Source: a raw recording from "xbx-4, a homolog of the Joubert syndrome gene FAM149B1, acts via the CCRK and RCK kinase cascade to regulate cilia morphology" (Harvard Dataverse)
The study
The authors study XBX-4, the worm homolog of the Joubert syndrome protein FAM149B1, in sensory cilia. The deposit holds GFP time-lapses of amphid, phasmid and AWA cilia in wild type and dyf-18 mutants (DYF-18 is the worm CCRK kinase), with kymographs and particle velocities. It includes recordings used for kymographs and ones filed as not moving or discarded, so movement should not be assumed.

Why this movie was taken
It is one of several dyf-18 mutant amphid recordings. It shows a live worm head at the amphid cilia. Grey is XBX-4::GFP, expressed from the xbx-4 promoter (promoter and tag order inferred from the file name); dendrites and tissue autofluorescence may also appear. Single plane, one channel (488 nm), 0.133 µm per pixel, 382 frames 0.301 s apart, 0 to 114.6 s. No stimulus is recorded; age, immobilisation and orientation are unknown. Smoothed, fixed contrast with gamma 0.64, no bleach correction; the brightest spots may clip. Probably motion-aligned by the authors, so shifting black edges and whole-image jumps or rotations can be artefacts.

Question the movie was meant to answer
Where is XBX-4::GFP in amphid cilia lacking DYF-18, and do any particles move along them, in which direction and how fast?

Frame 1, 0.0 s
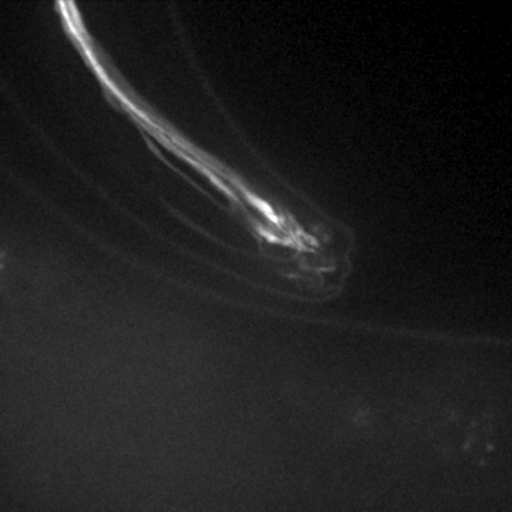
The amphid is the worm's main chemosensory organ: on each side of the head, a bundle of neurons sends dendrites to the nose, where most end in cilia that reach the environment through a channel made by glia. Each cilium grows from a base at the dendrite tip. In wild-type worms, kinesin-II and OSM-3 carry intraflagellar transport (IFT) trains outward along the middle segment, OSM-3 alone continues along the distal segment, and dynein brings them back. DYF-18, the CCRK kinase, helps regulate these motors and cilium length, so its loss may change where XBX-4 sits or whether it travels.

In this mutant, XBX-4::GFP fills the dendrite bundle all the way to the nose and is strongest in two clusters near the dendrite endings, probably the ciliary base regions and proximal cilia. Finer, weaker processes converge from there toward the nose tip, so some XBX-4 probably enters the cilia, although without a base or axoneme marker the boundary is uncertain. The short processes nearer the lips may belong to other sensory neurons, and the faint head outline is probably autofluorescence. The strong dendritic signal may partly reflect overexpression. The crowded cilia overlap, and one frame cannot show whether any particles move.

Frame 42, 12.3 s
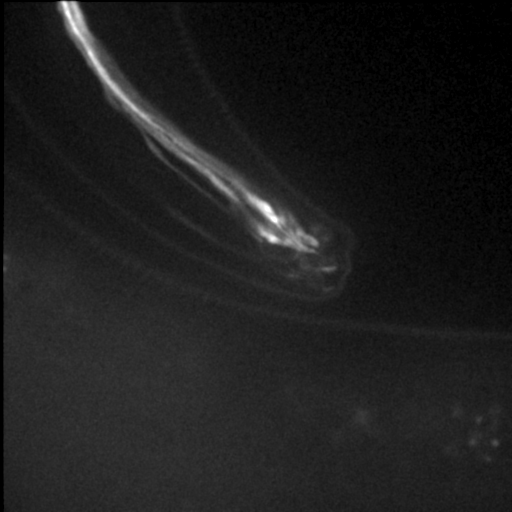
XBX-4::GFP keeps the same distribution over these 12 seconds: the mutant's dendrites stay filled, and both clusters at their endings, the probable ciliary bases and proximal cilia, hold their place and shape. The pool there is stable on this timescale, which fits either protein anchored near the base or continual arrival balanced by departure; steady fluorescence cannot separate the two.

No particle can be followed along the cilia or dendrites. That does not rule out transport: in wild-type cilia, IFT trains move at roughly 0.5 to 1.3 µm per second, so they could cross much of a cilium between the moments compared here, and bright, overlapping cilia would hide weak ones.

The fine processes near the lips do change, one fading while a short segment appears near the lip margin. The head probably tilted slightly through the single focal plane, as its outline also softens, so this is not good evidence that XBX-4 moved or that cilia changed length.

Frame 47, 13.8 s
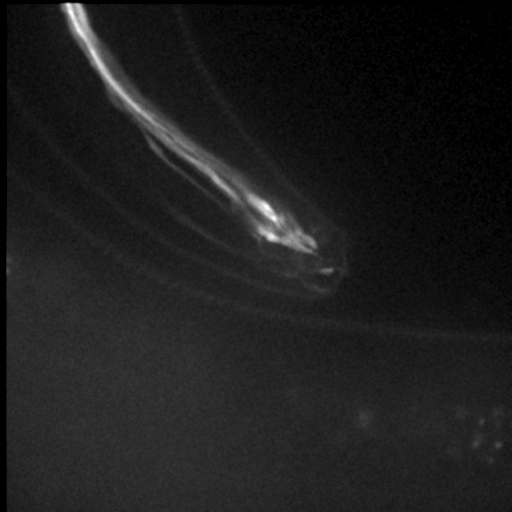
Successive moments 0.3 s apart now catch the mutant cilia fast enough that a train at wild-type IFT speed would advance only about 0.15 to 0.4 µm per step, yet no XBX-4::GFP particle can be followed in either direction. The earlier sampling gap therefore no longer explains the lack of visible movement, though 1.5 s is short and weak trains could still be lost in the bright, overlapping cilia. The two clusters at the dendrite endings and the streaks along the dendrites persist, which suggests that most visible XBX-4 here is a standing pool rather than discrete moving cargo.

The nose itself does shift: the lip outline draws slightly closer to the amphid endings and changes shape, while the fine processes beside it fade and the short lip segment looks shorter. Probably the live worm moved its nose slightly, carrying these processes partly out of the focal plane, so neither transport nor cilium shortening is needed to explain it.

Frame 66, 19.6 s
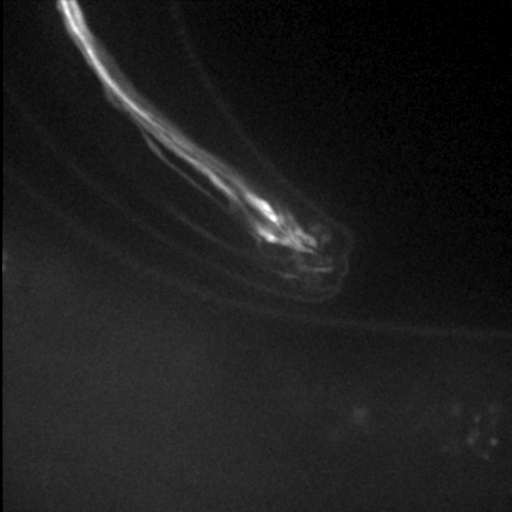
The worm's nose tilts back through focus while the mutant's XBX-4::GFP pool stays put. The tilted view lasts until about 18.5 s; over the last second the lip outline then moves outward from the amphid endings and rounded lobes come into view beside them, so the lips probably relaxed or rolled into a different optical section. The upper cluster, slightly dimmer during the tilt, brightens by about 6% along with them, which fits focus better than arrival of protein.

The fine process near the lips lengthens from about 1.6 to 3.7 µm and becomes thinner and dimmer, and a second short one shows behind it. Recovery this fast supports the earlier reading that focus, not cilium shortening, made it dwindle: a cilium would not be expected to regrow within seconds. These processes may be cilia of labial neurons that also contain XBX-4, though their identity is uncertain.

Both clusters and the dendrite streaks keep their pattern, and no particle can be followed in either direction. That extends the evidence for a largely standing pool, but weak trains could still be hidden, especially among the overlapping cilia.

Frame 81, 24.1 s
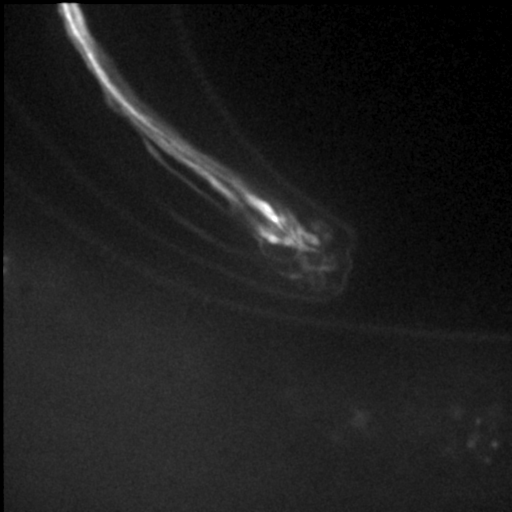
The mutant's XBX-4::GFP keeps its distribution until the worm flexes its head at the end of the interval. From about 23.8 to 24.1 s the dendrites just behind the endings swing about 0.5 µm relative to them, and the material outside the head shifts too, so the body moved rather than the protein. The two clusters at the dendrite endings keep their shapes. So do the long streaks along the bundle and the thin strand, probably a single dendrite or a small group, that splits off and runs back toward the endings. Lasting streaks that move as one with the bundle look more like XBX-4 spread along each dendrite than cargo moving in packets.

Near the lips, the straight fine process is still distinct through about 23.5 s, but by 24.1 s it looks fainter and broken, and blurred, curved outlines surround it. Coming with the flexing of the dendrites, this suggests a small tilt or roll of the head, not cilium remodelling.

No particle can be followed, but the moments compared are 0.6 to 0.9 s apart, so this tests for trains less well than the earlier 0.3 s steps.

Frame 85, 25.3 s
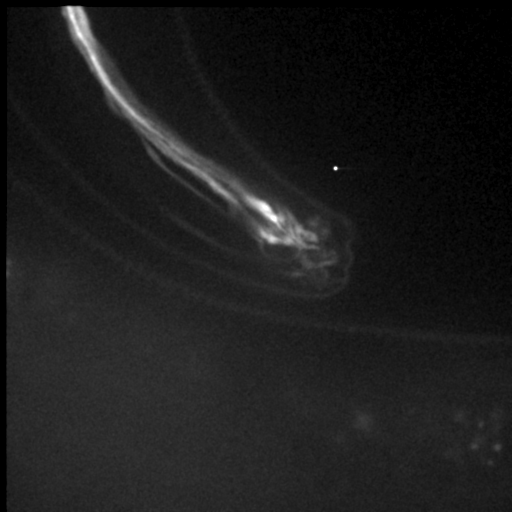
The worm completes its head flex over this second, and the mutant's XBX-4::GFP pool is carried along with the tissue rather than redistributed. The dendrites just behind the endings reach a displacement of about 0.8 µm, the bundle farther back is carried more, and the lips draw about 0.7 µm the other way, all relative to the amphid endings. The two clusters, the thinner cilia-like processes beyond them and the streaks along the dendrites keep their pattern. Because whole dendrites shift together, this is bending, not transport. No separate particle can be followed in either direction at 0.3 s steps, which modestly strengthens the case against bright trains, though 1.2 s is brief and weak ones could still be hidden among the overlapping cilia.

The fine process near the lips, faint and broken at 24.1 s, looks continuous again by about 24.7 s and is angled more toward the lip margin. It pivots with the lips as the head flexes; regrowth would not be this fast. The single bright point outside the head at 25.3 s is probably a detector hit, not released XBX-4.

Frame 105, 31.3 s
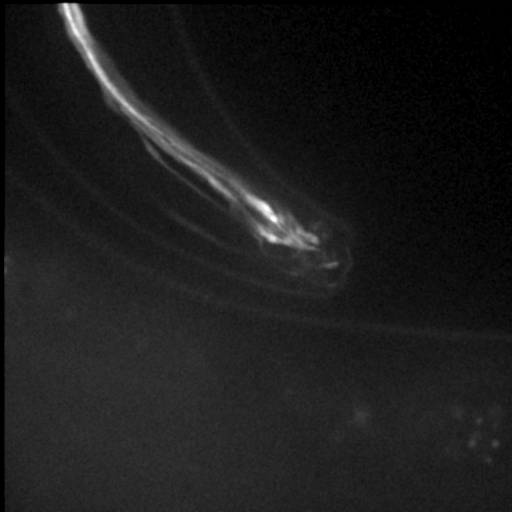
The mutant's XBX-4::GFP pool remains in place for another six seconds while the nose drifts through focus. Both clusters at the dendrite endings keep their shape and relative brightness, and so do the bundle's streaks and the thin strand that splits from it. Any exchange of XBX-4 at the probable ciliary bases must therefore be nearly balanced, or slow. No particle can be followed, but the moments compared are about 1 s apart, too coarse to exclude trains at wild-type speed.

Near the lips, the fine process stays extended through about 29 s, then by 30 to 31 s is reduced to a short, brighter segment near the lip margin, with a fainter second one beside it. The lip lobes and outline fade over the same period, so a slight tilt probably leaves only the ends of these possible labial cilia in focus. XBX-4 gathering at their tips could look similar, but the fading tissue around them makes that less likely.

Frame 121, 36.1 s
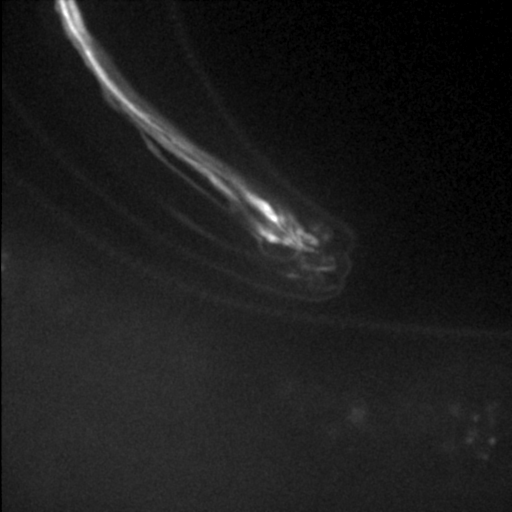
The mutant's head relaxes back from its flexed pose, and the possible labial cilia reappear with it. The dendrites behind the endings, displaced since about 24 s, are back in their original place relative to the endings by about 36 s. The labial process stays reduced to a short segment near the lip margin until about 33.7 s. From about 34.6 s the lip outline sharpens into separate lobes, and by 36.1 s the main process is again a longer, thinner line of about 3.5 µm, with another short segment farther back. Its return alongside the lips and the dendrites supports the 31.3 s reading that a tilt had hidden most of its length, and makes XBX-4 gathering at the tips less likely.

The XBX-4::GFP pool in the amphid endings persists. The lower cluster dims by about 4% by 36.1 s while the upper one brightens by about as much, as a small focus change would do without loss of protein. The dendrite streaks and the separate strand keep their pattern. No particle can be followed, though steps of 0.6 to 0.9 s again test only weakly for trains.

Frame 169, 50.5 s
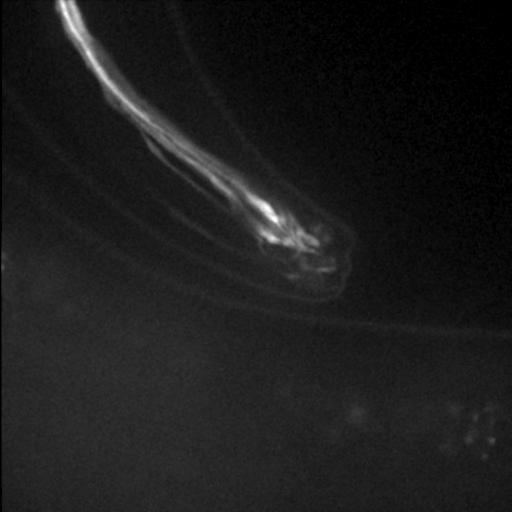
The mutant's XBX-4::GFP pool holds its arrangement through another 14 seconds, during the quietest stretch of nose movement so far. Both clusters at the dendrite endings, the streaks along the bundle and the separate strand keep their shapes and positions. Both clusters and the bundle lose about 3% of their brightness together, as expected from bleaching; the lower cluster does not fade faster than the rest, so the pool is not visibly redistributing between dendrite and cilium.

Near the lips, the main possible labial cilium is still present, though by 50.5 s it looks a little shorter and more angled, and a thin curved outline beside the lower cluster is fainter. Small shifts in focus probably explain both.

No particle can be followed, but the moments compared are 2.4 s apart, long enough for a wild-type-speed train to travel 1 to 3 µm, so this interval tests the stability of the pool, not transport.

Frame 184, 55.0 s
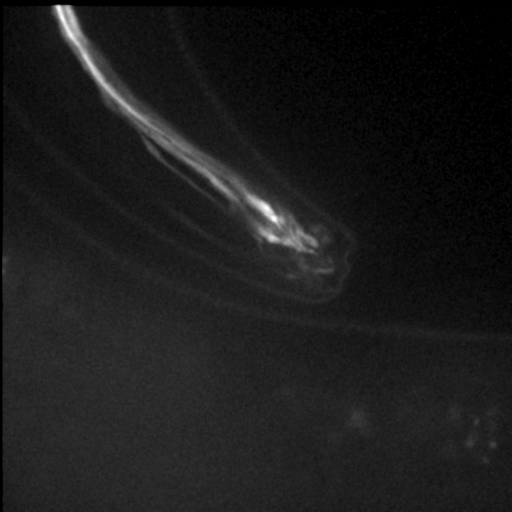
The mutant's XBX-4::GFP remains a standing pool, and the separate strand now offers a clear local test of that. Its broader, brighter stretch, just past where it leaves the bundle, stays in the same place throughout these 4.5 s, whereas a particle at even 0.5 µm per second would have travelled over 2 µm. It is therefore probably a fixed feature, such as a local swelling of the dendrite or two dendrites overlapping, rather than moving cargo. Both clusters at the dendrite endings also persist, and no particle can be followed, although steps of 0.6 to 0.9 s still test the crowded cilia only weakly.

The faint inner line, possibly another dendrite or the mouth lining, dims, as does the second short process near the lips, while the lip margin becomes more scalloped. The main possible labial cilium remains. A slight tilt probably explains these differences. The material outside the head shifts relative to the aligned amphid, so the worm probably moved its head slightly too.

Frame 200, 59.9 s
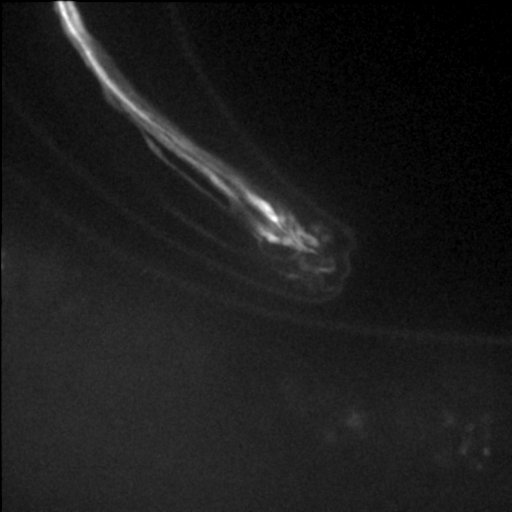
The mutant's XBX-4::GFP pool stays in place for another five seconds, so the protein at the probable ciliary bases is still either retained or exchanged in balance. Both clusters at the dendrite endings and the streaks along the bundle persist. The broader stretch of the separate strand also remains just past its branch from the bundle. Now fixed for almost 10 s, it fits a swelling or overlap of dendrites better than moving cargo.

Near the lips, the second short process and the faint tissue around the main one become somewhat clearer by 59.9 s, reversing the dimming seen at 55.0 s. The main possible labial cilium also looks slightly more angled. A small tilt back through focus probably explains this better than XBX-4 entering these processes.

No particle can be followed in either direction, but steps of 0.6 to 0.9 s would still miss weak trains among the overlapping cilia.

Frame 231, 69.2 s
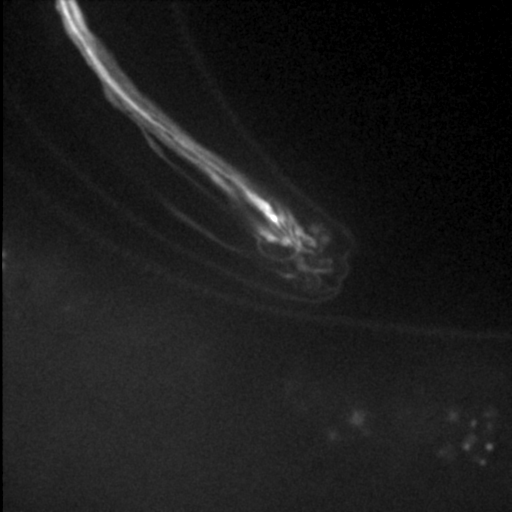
The mutant's nose first tilts out of focus and then, from about 68.6 s, a different optical section through it comes in, while the XBX-4::GFP pool itself holds steady. From about 61 to 68 s the main possible labial cilium is again only a short, bright segment near the lip margin, about 2 µm long, and the lip lobes fade, the same reversible change seen near 15 and 31 s. It is long again by 69.2 s.

Within that last 0.6 s or so the separate strand and the lower cluster dim, while the upper cluster brightens, the inner line sharpens and can be followed toward the labial region. A curved outline, faintly hinted at before, now forms a clear loop beside the lower cluster, which resolves into two spots. Several structures changing together this fast fits a focal shift better than XBX-4 moving between cells. Granular material outside the head sharpens too, so the whole sample probably shifted in depth, perhaps with a small roll of the head.

The inner line's course toward the possible labial cilia makes a dendrite somewhat more likely, though mouth lining remains possible. The loop could be a bent or wing-like ciliary ending, or tissue around the mouth. The thin processes beyond the upper cluster look better separated, but no particle can be followed.

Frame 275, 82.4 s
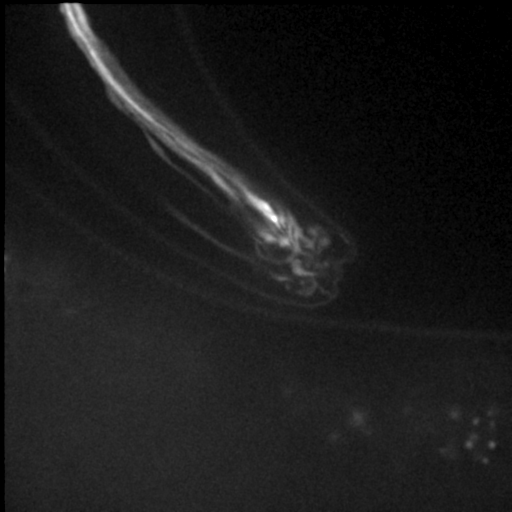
The mutant's XBX-4::GFP pool keeps its arrangement for another 13 seconds, while the lips around it change shape late in the interval. The upper cluster, the bundle's streaks and the inner line persist throughout. The separate strand's broader stretch stays just past its branch point and looks somewhat clearer again by about 78 to 82 s, so its dimming at 69.2 s was probably focus rather than lost protein. The loop beside the lower cluster also lasts, fading slightly at the end. It is therefore a standing structure, though still either a bent or wing-like ciliary ending or tissue around the mouth.

Little changes near the lips until about 76 s. By 80 to 82 s the lip margin is more deeply notched, rounded outlines appear, and the main possible labial cilium looks shorter and hooked. The lips probably flexed or rolled, carrying it partly out of focus, rather than the cilium remodelling.

No particle can be followed, but steps of 2.1 to 2.4 s are too coarse to test for trains.

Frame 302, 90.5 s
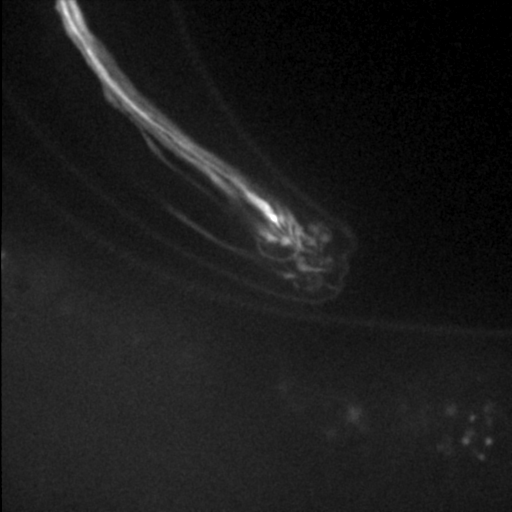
The mutant's lips draw back further and then return, while the XBX-4::GFP pool keeps its arrangement. From 82.4 to about 84 s the main possible labial cilium shrinks to a compact, bright hook of under 1 µm and the lip margin retracts. This pose holds until about 88 s. By 90.5 s the lower lip margin bulges outward again, the rounded outlines inside it fade, and the process is again straighter and nearly 3 µm long. The dendrites behind the endings shift slightly and return at the same times, so the head probably flexed and relaxed; a cilium would not be rebuilt within two seconds.

The upper cluster dims by about a tenth while the lips are drawn back and regains its brightness with them. That reversal fits focus, not loss of protein. The lower cluster, the bundle's streaks and the strand's broader stretch persist, so XBX-4 at the probable ciliary bases still looks retained or exchanged in balance.

The loop stays attached to the lower cluster while the lips shift, and its outline is again clear. This modestly favours a bent or wing-like ciliary ending over tissue around the mouth, though its identity remains unproven.

No particle can be followed, but steps of 1.2 to 1.5 s are too coarse to exclude trains.

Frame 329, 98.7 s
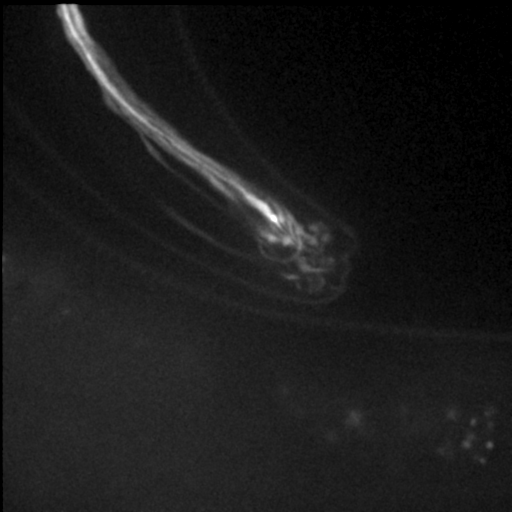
The mutant's XBX-4::GFP pool still shows no net redistribution over eight seconds, so XBX-4 at the probable ciliary bases remains retained or exchanged in balance. Both clusters at the dendrite endings and the streaks along the bundle persist. The separate strand's broader stretch is still just past its branch point, again as expected of a fixed swelling or overlap rather than cargo.

The worm shifts slightly near the end, as material outside the head is displaced relative to the aligned amphid. By 98.7 s the inner line is dimmer and harder to follow toward the lips, while the loop beside the lower cluster looks rounder and more complete, and rounded outlines near the lower lip become clearer. A small tilt probably explains these opposite changes better than XBX-4 moving between structures. The rounder loop could be the edge of a wing-like cilium, but a ring of tissue would also fit.

No particle can be followed, though steps of 1.2 to 1.5 s would miss trains.

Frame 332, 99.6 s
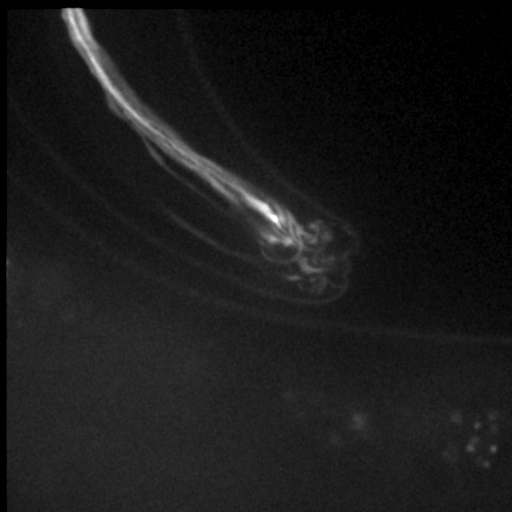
The worm flexes its head again, carrying the mutant's dendrites about 0.4 µm relative to the amphid endings in 0.9 s, while the XBX-4::GFP pool shows no movement of its own. The separate strand and the inner line are the most useful places to look because they lie clear of the bundle. Both keep a smooth profile, and the strand's broader stretch travels with the whole bundle and keeps its place just past the branch point, so its motion is the tissue's, not cargo transport. Cargo moving along the strand at 0.5 to 1 µm per second would have gained about 0.5 to 0.9 µm on that branch point. This fits XBX-4 spread along each process, but 0.9 s is short and weak or infrequent cargo could be missed, although 0.3 s is the finest sampling since 25.3 s.

Both clusters and the loop beside the lower one persist. Near the lips, the rounded outlines change only slightly, while material outside the head shifts in the same direction as the dendrites. The head moved, with no sign that XBX-4 redistributed.

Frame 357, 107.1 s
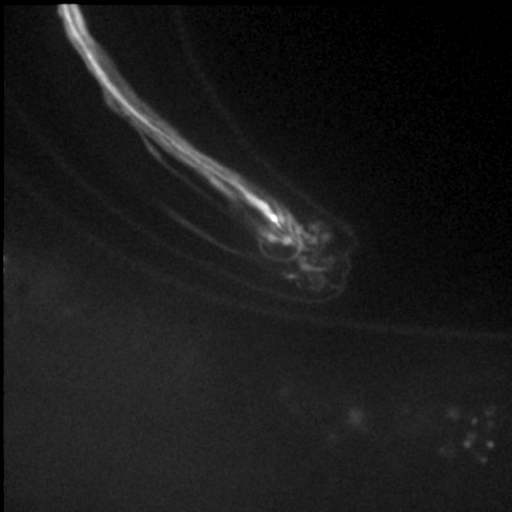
The mutant's head relaxes partly from its flex, and XBX-4::GFP still shows no net redistribution, so the pool at the probable ciliary bases remains retained or exchanged in balance. The dendrites behind the endings stay displaced until about 105 s and then move back by about half a micrometre as a unit. Both clusters and the dendrite streaks persist, and the separate strand's broader stretch stays just past its branch point for another 7.5 s. The upper cluster dims by only about 4%, which bleaching or a small focus change could do without loss of protein.

The loop beside the lower cluster stays closed and keeps its size, so it is a stable structure rather than a passing fold. That fits either a wing-like ciliary ending or a ring of tissue. Near the lips, the main possible labial cilium ends up thinner and straighter, while the second short process shrinks and the rounded outlines fade. These changes together again suggest a slight tilt rather than remodelling.

No particle can be followed, but steps of 1.2 to 1.5 s are too coarse to exclude trains.

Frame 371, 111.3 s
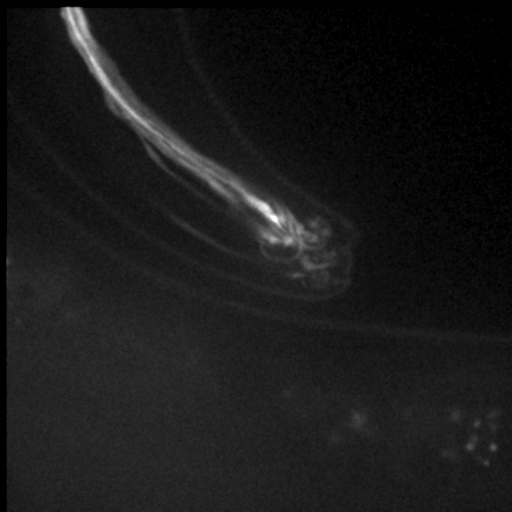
The mutant's head flexes once more, and its XBX-4::GFP pool moves with the tissue without redistributing. The dendrites behind the endings finish returning by about 109 s, then swing about 0.6 µm relative to the endings between about 109 and 111.3 s, most of it in the last second. The bundle's streaks and the separate strand's broader stretch shift together and keep their order, as spread-out or anchored protein should and independent cargo would not. Both clusters keep their brightness to within about 2%, so protein at the probable ciliary bases still looks retained or exchanged in balance.

The loop beside the lower cluster keeps its size but its rim is fainter by the end, while the main possible labial cilium looks blurrier and more curved and the lower lip margin smoother. The lips probably tilted slightly through focus with the flex. The dimming does not settle whether the loop is a wing-like ciliary ending or a ring of tissue.

No particle can be followed in either direction, though steps of 0.6 to 0.9 s test only weakly for trains among the overlapping cilia.

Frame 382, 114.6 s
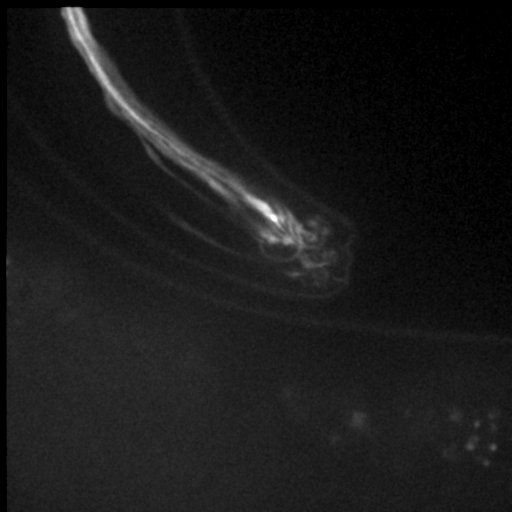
The mutant's XBX-4::GFP pool ends the recording in the same places where it began, concentrated at the probable ciliary bases and proximal cilia and spread along the dendrites, although the lower cluster has looked dimmer since the focal shift near 69 s. Over these last 3.3 s, both clusters, the bundle's streaks, the inner line and the separate strand's broader stretch hold their places. The loop also persists, its identity still unresolved. Near the lips, the second short process looks slightly longer and the lip margin sits slightly closer to the amphid endings, probably another small tilt.

Across nearly two minutes, XBX-4 shows no visible net redistribution, so it is probably retained, or exchanged in balance. It does appear to reach cilia-like processes without DYF-18, although no marker confirms the ciliary boundary. Kymographs along the strand, the inner line, the bundle and two cilia-like processes show stationary bands rather than repeated sloping tracks. Trains adding about 10% to the local signal every few seconds at 0.6 to 0.8 µm per second should have stood out, so frequent bright trains are unlikely, but weaker or rarer ones remain possible and no direction or speed can be given. Only matched wild-type recordings could show whether losing DYF-18 causes this pattern.

